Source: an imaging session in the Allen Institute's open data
# Rarely, but on time: an hour with one neuron near the top of mouse visual cortex

The neuron described here fired 123 times in 65 minutes, counting a burst as one event. It once stayed silent for more than four minutes while the mouse watched. In a short experiment it could easily have been listed as unresponsive.

Yet its few events were far from random. When a five-minute movie of shifting stripes came round again, up to 56 minutes later, the cell fired at some of the same instants, typically to within 35 ms. It skipped most of those instants on any one showing, and it skipped nearly all of them when the mouse stood still. The picture on the screen seems to set when this cell may fire, while the state of the animal helps decide whether it does.

The same movie had a second, unexpected effect. Each time it played, the cell's resting fluorescence slowly sank, on average by 10% beyond its steady fading.

## The cell and the experiment

Excitatory neurons in layers 2 and 3 of primary visual cortex combine input from layer 4, from their neighbours and from other cortical areas, and pass the result to deeper layers and higher visual areas. They have the lowest firing rates of the excitatory cells in this cortex and the strongest tendency to burst (Senzai and colleagues, Neuron, 2019).

This cell lay in the left primary visual cortex of a 15-week-old male mouse, at a recorded depth of about 83 µm. That is very shallow, and probably places it at the upper edge of layer 2. It had been labelled with a dilute virus that favours excitatory neurons. It carried a red calcium indicator, RCaMP3, and a green glutamate sensor, and a two-photon microscope visited its cell body and dendrites about 69 times a second.

Only one trace from the session is available. It is unlabelled, and could not be corrected for movement or light from nearby tissue. Its sampling rhythm and the shape of its transients point to calcium in the cell body, and it is read that way here. Everything below therefore concerns the output of one cell in one mouse. Its synaptic inputs were not available.

The mouse was head-fixed on a disc and had no task. It ran 65% of the time, typically in ten-second bouts separated by three-second pauses. The screen showed interleaved blocks of four kinds:

- Drifting gratings in eight directions, plus a blank, 20 times each for two seconds.
- Three clips from the film Touch of Evil, five times each.
- Shuffled versions of those clips, five times each.
- A five-minute movie of "zebra noise", a pattern of continually deforming black and white stripes, five times.

A light sensor on the screen and the microscope's own timing pulses shared one clock, which ties the cell's activity to the display to about one screen refresh.

## 1. The cell's output comes in rare, countable steps

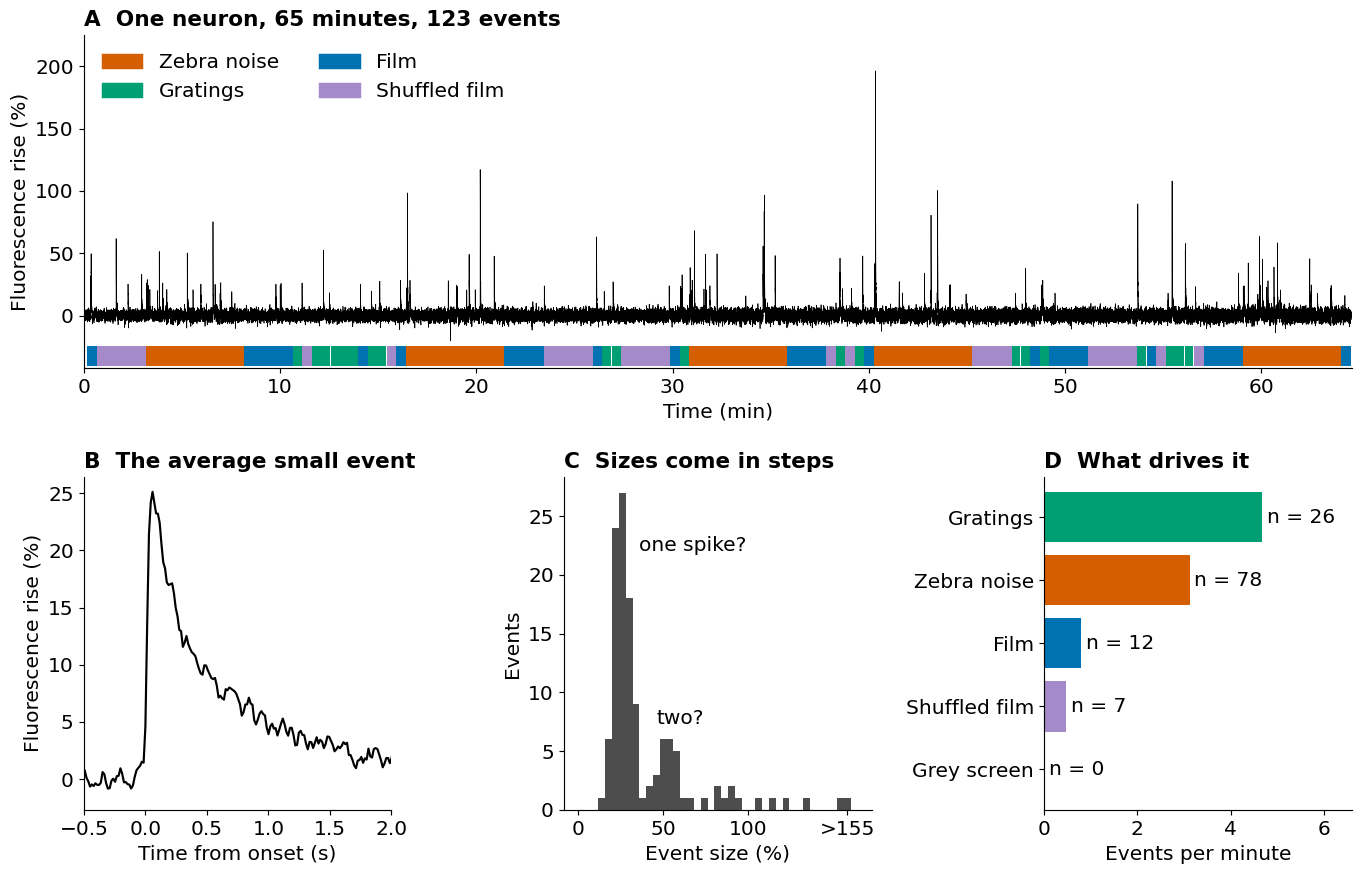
The cell produced 1.9 events a minute. The median wait between events was 15 s, and the longest was 253 s.

Most events were alike. Of the 123, 86 formed one group around a 27% rise in fluorescence, about six times the noise of a single sample. These small events rose in about 45 ms and fell halfway back in 0.26 s. Another 23 clustered around 53%, almost exactly double, and 14 were larger still. Events of double size or more were 30% of the count but supplied 55% of the summed amplitude.

The simplest reading is that the small step is one action potential, the double step is two, and the rest are bursts. RCaMP3 is known to report single spikes in living mice (Yokoyama and colleagues, Nature Methods, 2024). On that reading the cell fired about 190 spikes in the session, or 0.05 per second. No electrode confirmed this, so the smallest step could itself be a short burst.

The silence does not come from a fading signal. The small step shrank from 29% to 22% over the hour but stayed well clear of the noise, and the four quarters of the session held 32, 32, 29 and 30 events. More probably the cell rests far below threshold and crosses it only when many inputs coincide.

## 2. Stripes drive it, and film barely does

The cell fired 4.7 times a minute during gratings and 3.1 times a minute during zebra noise. It managed only 0.8 a minute during film and 0.5 during shuffled film. The zebra response was steady, with 16, 14, 17, 13 and 18 events on successive showings. Running cannot explain the fivefold gap between zebra noise and the films, because the mouse ran for 61–69% of each kind of block.

Intact and shuffled film drew 12 and 7 events in 15 minutes each, too few to tell apart (p = 0.36). The cell was not blind to film, however. On three of five showings of one clip it fired 11.9 s after the start, all within about 50 ms (p = 0.004 against randomly shifted showings). Those three included the first and last blocks of the session. No other moment in three minutes of footage drew a repeat, and no moment of shuffled film did.

On a plain grey screen the cell never fired, except just as a grating vanished. Grey time totalled 213 s, in which its average rate would have yielded about seven events. Most of this time came in one-second gaps between gratings, so it sets only a loose limit on spontaneous firing. Nor did the cell signal change as such: 55 block onsets were followed by just one event within half a second, which is about chance.

A likely explanation is that the cell needs a strong edge of the right tilt in the right place. Gratings and zebra noise sweep such edges across the screen constantly, whereas a film, probably lower in contrast, may seldom put one there. This is a guess, since the movie frames were not available for mapping the receptive field.

## 3. Its timing is precise, but it usually lets the moment pass

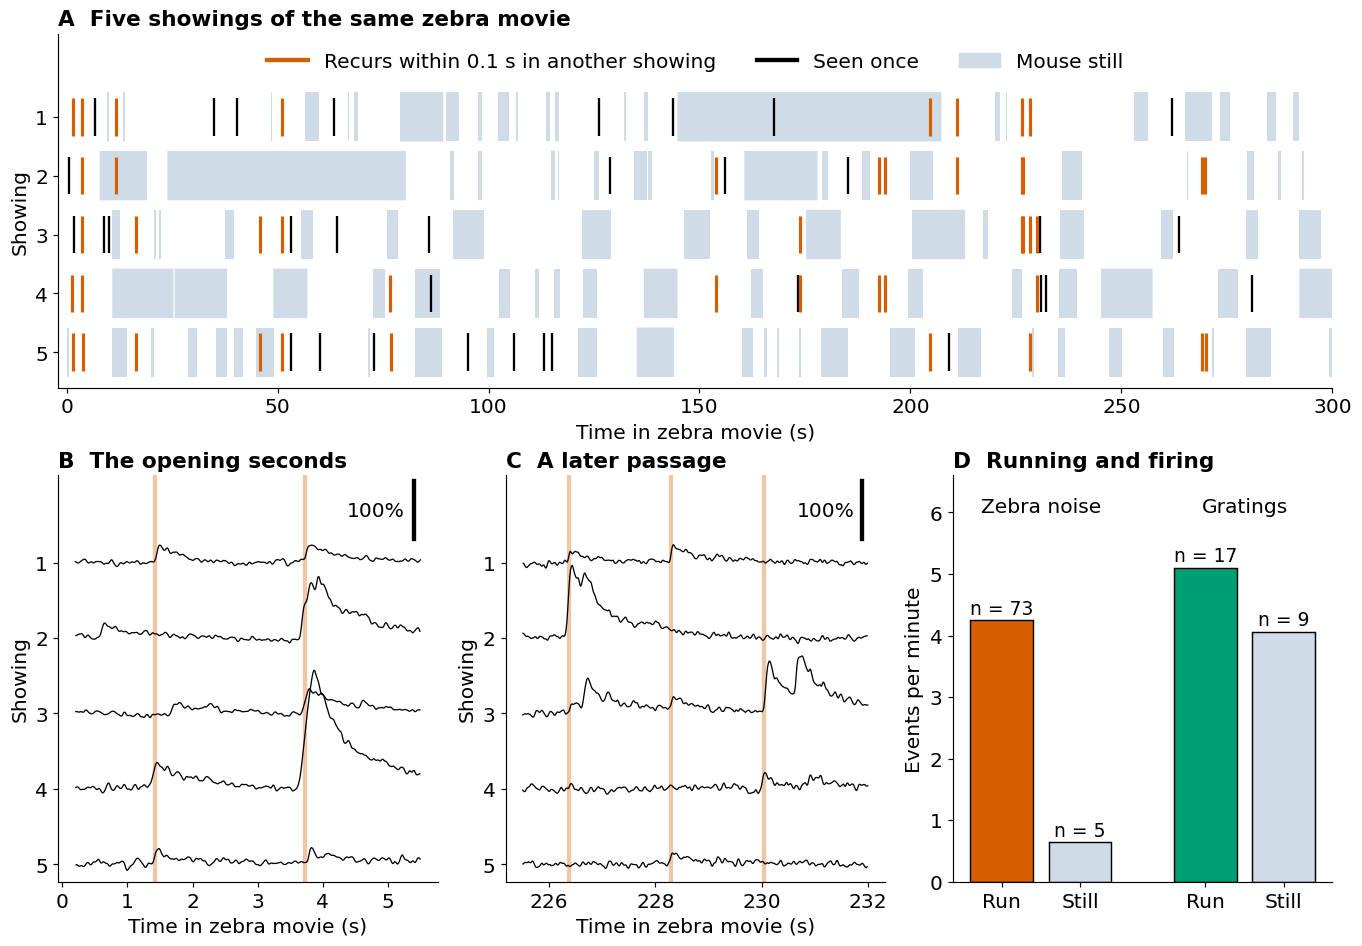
Of the 78 events during zebra noise, 45 fell within 0.1 s of an event at the same point in another showing. Sliding the showings randomly against one another gave about 3 such matches, and never more than 18 in 10,000 tries. Jittering each event by up to a second gave about 10, so the agreement is much finer than a slow swell in excitability. Events that came within a quarter of a second of each other across showings differed by a median of 35 ms, about one movie frame.

Reliability was another matter. The events marked 52 distinct moments in the movie. The cell answered 33 of them once, 14 twice, four on three showings and only one on all five. Having fired at a given moment, it had a 22% chance of doing so on any other given showing.

The misses were complete. On 145 occasions when the cell passed over one of its moments, with no other event nearby, the average rise was 0.1%, against 27% for a small event. The successes varied widely in strength. The one unfailing moment came 3.7 s into the movie. Its five onsets spanned only about 0.1 s, but the response ranged from one step to roughly ten, although the mouse was running every time.

The set of moments showed no drift within the hour. The first and last showings, 56 minutes apart, shared five, as many as any pair. Overlap was unrelated to the time between showings, although ten pairs make a weak test.

A threshold would produce this pattern. Each showing probably delivers much the same brief peaks of excitation, which fix the timing. A fluctuating background then decides which peaks become nothing, a spike or a burst. Shifts of gaze, which were not measured here, could also cause misses. Over weeks, other neurons in this area likewise keep the timing of their movie responses while the strength varies (Xia and colleagues, Nature Communications, 2021). This cell shows a similar split within a single hour.

## 4. Running opens the gate for zebra noise, but gratings get through without it

During zebra noise the cell fired 4.3 times a minute while the mouse ran and 0.64 times a minute while it stood, a ratio of nearly seven. Running took up 69% of the time and held 73 of the 78 events (p < 0.001 against time-shifted running). The bias appeared in all five showings.

The mouse did not simply happen to run during the effective parts of the movie. Having fired at a moment on one showing, the cell fired there again on 29% of passes made while running and 3% of passes made while still. Movement of the brain is also an unlikely cause. The noise and the size of the small step were similar in both states, and the events kept time with the movie.

There was no sign that running alone excites the cell. The mouse ran through two thirds of the brief grey-screen time without a single event. The second and a half around 233 starts of running held only 3 events, where the average rate predicts 11.

Gratings go against any simple rule that this cell needs running. They drew 5.1 events a minute during running and 4.1 during stillness, including two of the session's largest bursts. The ratio is 1.3, with a 95% interval of about 0.6–2.8, against about 3–16 for zebra noise. The two differ (p ≈ 0.007), but the comparison rests on only five and nine events during stillness.

Running is known to raise the visual responses of excitatory cells in this area while having little effect on them in darkness. Its effects on inhibitory cells also depend on the visual context (Pakan and colleagues, eLife, 2016). Neuromodulators such as noradrenaline and acetylcholine are likely contributors. One guess for the difference here is that a well-matched grating can push the cell over threshold unaided, whereas a fleeting zebra edge needs a boost. Another is that minutes of unbroken stimulation depress the circuit in a standing mouse, while the pauses between gratings let it recover. Running cannot be separated here from the arousal and pupil widening that usually accompany it.

## 5. The cell prefers one orientation and follows the passing bars

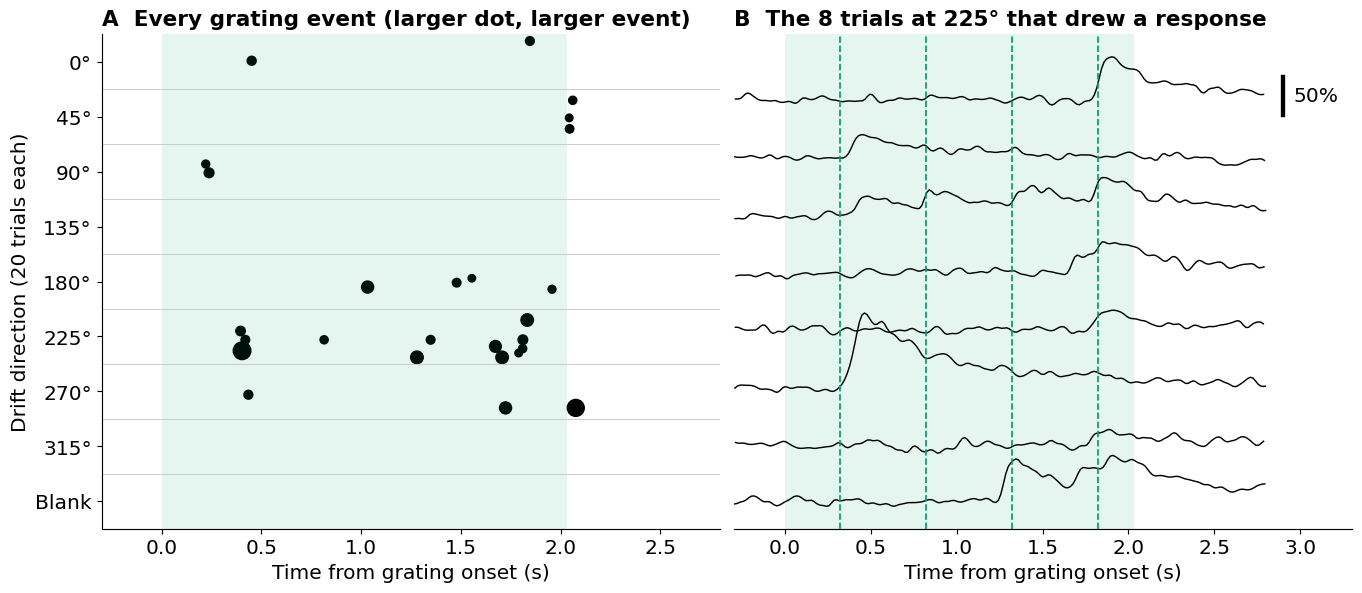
Twelve of the 26 grating events came at one oblique direction, 225° in the display's convention. The two neighbouring directions drew four and three, and the opposite direction drew three. The two directions at right angles drew none in 40 trials. The orientation preference is well beyond chance (p ≈ 0.001 against shuffled trial labels).

The preference for one direction along that axis is less secure. Even the best grating worked on only 8 of 20 trials, and six of those eight came in the later ten.

The gratings moved at two cycles a second, and the cell tended to fire at a fixed point in the cycle, marked by the dashed lines in the figure. On one trial it stepped up four times, once for each passing bar. At the best direction, locking to the cycle was 0.67 on a scale from 0 to 1 (p = 0.025). It was also clear across all directions when each was allowed its own phase (p = 0.002). This suggests a simple cell, whose receptive field has separate regions for light and dark, so that a bar excites it only in one position. Such a field would also account for the sharp timing in zebra noise.

The response did not die away over the two seconds. The four successive cycles held 7, 2, 4 and 13 events, although the last cycle's lead over the first is within chance (p ≈ 0.3). Four of the late events, including all three at the opposite direction, began within 45 ms of the grating's disappearance. That is probably too soon to be a response to it, and the rest of the gap was empty.

## 6. The zebra movie's opening is one of two rich passages

The first 12 s of zebra noise held 15 of the 78 events, a rate of 15 a minute against 2.6 for the remainder. Every showing contributed at least two. These were not responses to the switch itself, since only one came in the first second and most fell on recurring moments of the movie.

Adaptation is the obvious candidate: a circuit accustomed to film meets high contrast with its gain still high, then turns it down. Two observations argue for caution. A passage nearly four minutes in drew 13 events in the same span, so the cell could still respond strongly. The movie also always began with the same frames, so a fresh circuit cannot be told from a lucky opening.

The end of the movie brought no rebound. After each of the first four showings the cell stayed silent for 97–161 s. The films that followed were weak stimuli anyway, so this does not establish an after-effect.

## 7. Zebra noise slowly dims the cell, whether or not it fires

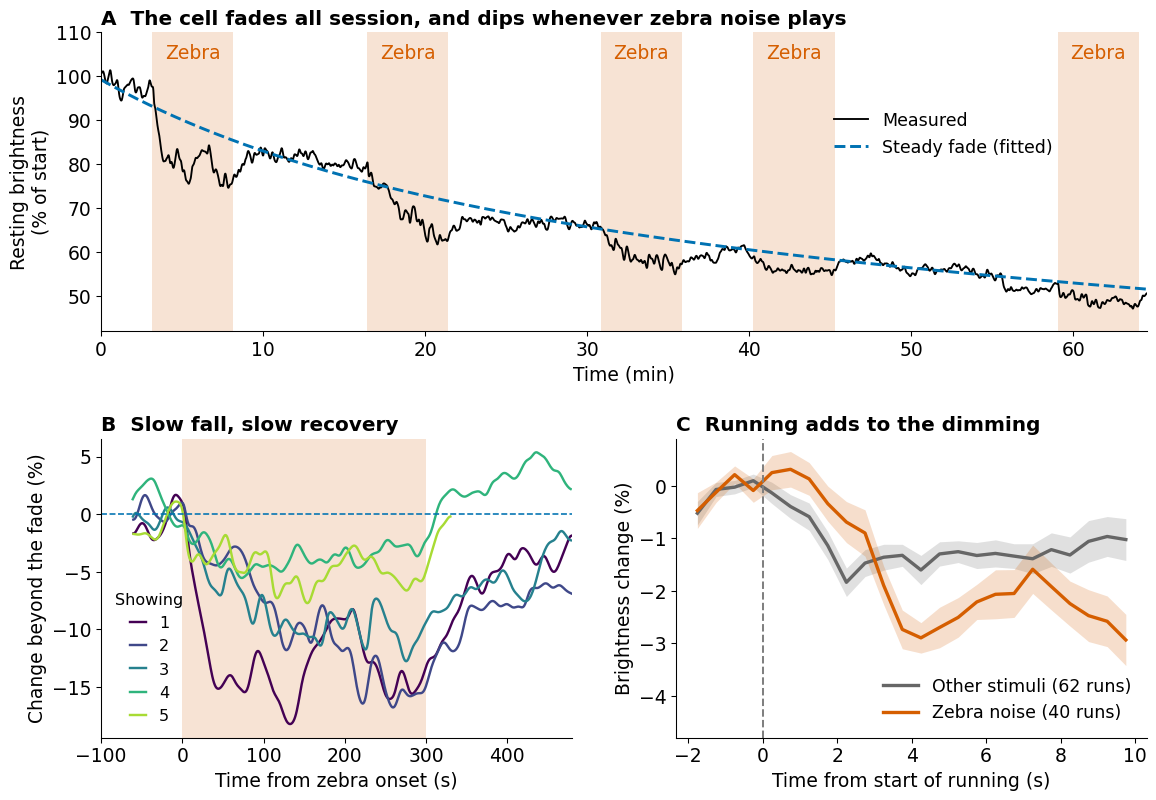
Between events, the cell's brightness halved over the session, probably through bleaching or drifting focus. On top of this fade, it dipped whenever zebra noise played. Brightness fell by 22%, 21%, 15%, 7% and 9% over the five showings, or by about 15%, 16%, 11%, 3% and 6% after allowing for a steady fade. Between 30 and 60 s after onset the fall averaged 7%, against under 1% over equal intervals elsewhere (p < 0.001). Each time the movie ended, brightness recovered by 3–5% within half a minute. The decline looks like a staircase, but a steady fade with dips that reverse over a few minutes fits it as well as lasting steps do.

The cell's own firing is an unlikely cause. During one stretch of nearly two minutes without an event, brightness fell by about 11%, and events outside zebra noise left no dip on average. Stray light from the screen does not fit either. The change took tens of seconds, and the signal between events did not follow the movie frame by frame.

Running added to the dimming. Four to six seconds into a run, where the gap was clearest, brightness was down 2.5% during zebra noise and 1.3% during other stimuli (p < 0.001), although the zebra dip began later. The combination that best drove the cell's firing in the movies, zebra noise plus running, thus also dimmed it most.

The dimming is unlikely to be inhibition of a cell that was already almost silent. More probably it reflects hard work in the surrounding tissue. Dilating blood vessels absorb light, and visual stimuli dim even a calcium-insensitive fluorescent protein in this area (Yogesh and colleagues, eLife, 2025). In that study, however, the start of running brightened cells by about 1%, the opposite of what happened here. Active tissue may also become more acidic, which would dim an indicator of this family, or it may swell and shift the cell out of focus.

A shift of focus might also explain one abrupt, lasting drop of 6% during gratings. A single trace cannot choose among these causes. It does show that the choice of stimulus can move a neuron's baseline by a third to a half of one of its small events.

## What this cell suggests

A downstream neuron listening to this cell would learn little from its silence, because the cell ignores its own effective stimuli most of the time. An event, by contrast, says a good deal: that a particular pattern, probably an oblique edge in a particular place, has just gone by. During zebra noise it also raises the chance that the mouse is running from 69% to 94%.

One cell, chosen by an experimenter and carrying two foreign sensors, cannot show how common this behaviour is in upper layer 2. It does make a testable prediction. If the threshold account is right, glutamate input to its dendrites should rise at the same moments on every showing, including the roughly four in five on which the cell body does not repeat its response.

